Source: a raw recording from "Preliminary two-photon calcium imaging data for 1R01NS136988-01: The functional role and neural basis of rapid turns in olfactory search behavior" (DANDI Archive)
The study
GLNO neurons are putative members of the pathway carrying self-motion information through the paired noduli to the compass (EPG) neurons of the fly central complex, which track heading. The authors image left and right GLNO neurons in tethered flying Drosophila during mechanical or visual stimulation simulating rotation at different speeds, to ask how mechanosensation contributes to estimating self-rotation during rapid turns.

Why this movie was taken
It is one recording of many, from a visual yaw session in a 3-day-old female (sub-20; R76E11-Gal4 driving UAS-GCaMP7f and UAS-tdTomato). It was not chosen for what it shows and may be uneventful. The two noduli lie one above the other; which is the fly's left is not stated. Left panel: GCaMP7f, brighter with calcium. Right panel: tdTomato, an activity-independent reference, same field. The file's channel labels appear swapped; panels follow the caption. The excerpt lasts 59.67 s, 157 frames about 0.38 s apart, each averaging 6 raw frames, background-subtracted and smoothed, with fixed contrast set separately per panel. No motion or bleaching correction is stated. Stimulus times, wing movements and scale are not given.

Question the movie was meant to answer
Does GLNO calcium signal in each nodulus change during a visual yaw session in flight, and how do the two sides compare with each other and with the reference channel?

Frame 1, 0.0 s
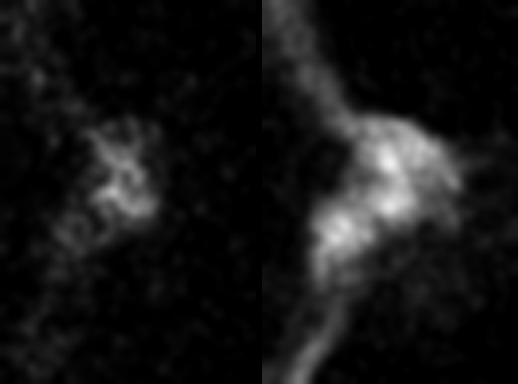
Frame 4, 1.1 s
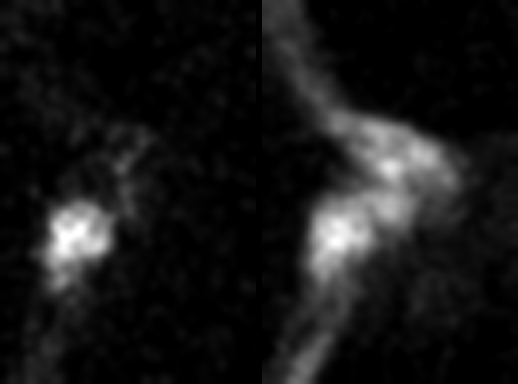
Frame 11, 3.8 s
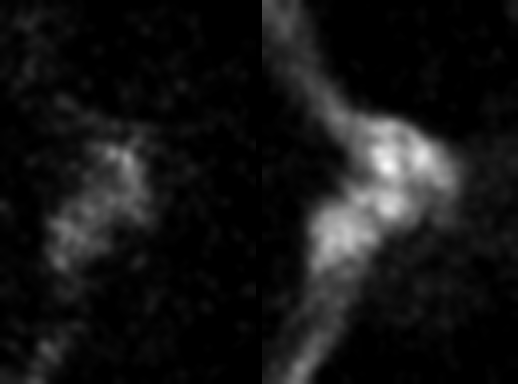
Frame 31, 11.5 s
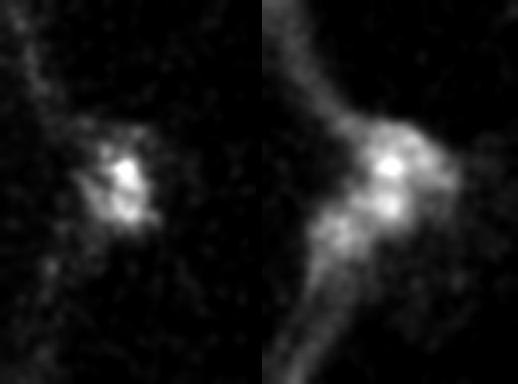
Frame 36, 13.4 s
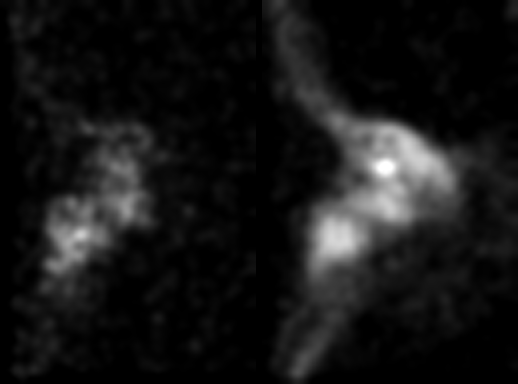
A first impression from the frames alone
Reciprocal left-right GLNO calcium follows a long-then-short lower-nodulus pattern recurring about every 12.5 s. Seen: GCaMP7f dominance alternates between the noduli. Long lower episodes centre near 2, 15, 26, 38 and 51 s, with short ones near 6.5, 19, 44 and 56 s, while both tdTomato arbors stay in place. Known: PEN neurons on the two sides shift the EPG bump in opposite directions, so a left-right difference could act as a turn signal. Inference: GLNO cells probably follow a repeating yaw sequence even though a tethered fly gets little real rotation, either through vision or through attempted turns. The earlier notes report similar timing in four other visual yaw recordings, which favours a stimulus link over a private rhythm. Episode lengths still vary from under one second to about five or six, so something is added to the repeating drive.

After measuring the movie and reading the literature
Left-right turn signals follow a shared 12.5-second rhythm
In tethered flying flies, nerve endings on the two sides of the brain's navigation centre take turns being active, and a slow 12.5-second swing is timed alike in all five flies filmed in a visual session (weakly in one), probably because they saw the same moving display, while faster switches are not shared.

What cannot be settled comes first: without the stimulus log, wing-stroke record, darkness or a non-flying fly, the cause of this rhythm is inferred.

GLNO neurons feed the P-EN cells that move the fly's compass. In this fly, calcium in the two noduli is strongly reciprocal (r = -0.76), while the reference arbor shifts by at most 0.65 raw pixels, unrelated to the calcium difference. All six movies alternate (r -0.62 to -0.81). The reference flickers with GCaMP, probably by bleed-through, so it is not a perfectly flat control.

Long lower-nodulus episodes occur in five of five cycles, near 2, 15, 27, 38 and 51 s; short ones in four of five, the one near 31.7 s being effectively missing. The detailed pattern predicts held-out cycles in this fly better than a sinusoid (R2 0.46 against 0.25), so it is more than chance here.

The strongest result is across animals. On each recording's own clock, five of five visual flies share phase at 12.5 s (p = 0.003). This survives removing the weakest fly (p = 0.008), regressing out image shift (p = 0.001) and searching across periods. A template from four flies predicts the fifth (mean r 0.55). Against it, fly 174 alone is not significant (p = 0.156), phases spread over about 2 s, and the index correlates with image shift in 174 and 157 (-0.73, -0.68). The rhythm is not detected in one of one mechanosensory fly, a thin control. A shared clock is therefore well supported; that it is a 0.08 Hz yaw programme is inference.

The long-then-short order is not common property: second-harmonic phases are random across flies (R = 0.10) and residuals do not agree (r -0.27 to 0.23). A third harmonic is borderline (p = 0.06). Attempted turns, a fly-specific trial order and noise all remain open.

Could processing create this? Averaging six raw frames (0.38 s) and smoothing blur fast switches and may alias wingbeat-linked motion, but cannot make one nodulus rise as its neighbour falls on a 12.5 s clock. Single-plane imaging leaves depth motion possible. Excerpts hold under five cycles, and their starts cluster modulo 12.5 s (p = 0.008), so choice of excerpt may favour clear cycles; by itself it should not align separate recordings on their own clocks.

P-EN cells were already seen flip-flopping in walking flies. What remains new is the same behaviour in an input cell type in flight; the unshared switches are unexplained.

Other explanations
1. Private left-right oscillator as source of the 12.5 s swing: under 5%. Five flies share phase on the recording clock (p 0.003). Still open for the other switches, since the mechanosensory fly alternates too (r -0.62).
2. Display-evoked steering with GLNO following motor or haltere signals: untested without wing data; about 35% as a substantial contributor.
3. Long-then-short as a waveform of a common stimulus: about 15%. Against: second harmonic unaligned (R 0.10) and, in 169, 157 and 172, extra harmonics hardly improve held-out prediction. For: 154 (0.25 to 0.46) and 174 (0.06 to 0.18) do improve, so fly-specific stimulus order could restore it; third harmonic is borderline.
4. Motion or focus: under 3% for 154. Not negligible elsewhere: shift correlates with the index in 174 (-0.73) and 157 (-0.68), and regression removes 57% and 46% of index variance. This may be overcorrection, because bleed-through can move the registered image. The shared phase survives.
5. Processing and excerpting: see the report. Clip starts cluster modulo 12.5 s (p 0.008), so clip-time alignment proves little. Choosing clips by activity would align private rhythms in clip time, not on the recording clock, unless the starts were also clock-locked. This remains a caveat, under 5%.

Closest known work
Nearest: PMC5440168 (opened): P-EN calcium 'flip-flopping of activity between the two noduli' tracks turns, r 0.65 with rotational velocity, N = 10 flies. Same: reciprocal nodulus calcium as a turn signal. Left as new: it is seen in GLNO, an input to P-EN, in tethered flight, with a swing on a common clock in 5 flies.
PMC10175609 (opened; locust): columnar nodulus neurons tuned to direction of simulated yaw; GLNO-like TN cells proposed as asymmetric input. Differs: species, single-neuron recordings, not GLNO calcium.
PMC9477501 (opened at GLNO passages; connectome): GLNO provides input to PEN. Anatomy only.
PMC11703117 (not opened; title and abstract): model of locust angular velocity integration.

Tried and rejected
Clip-time alignment was set aside because clip starts cluster modulo 12.5 s. A second shared rhythm: the 4.2 s power peak is only weakly aligned (R about 0.6; third harmonic p 0.06). High alignment at low power (such as 0.40 Hz) was not pursued among many frequencies. My earlier wording that the short phase was simply inconsistent is narrowed: it repeats within 154 but is not shared. 'Nearly all-or-none' was dropped as a general claim because of 174. The pairwise cross-correlation in a check stopped on a non-overlapping pair and was repeated in a check.

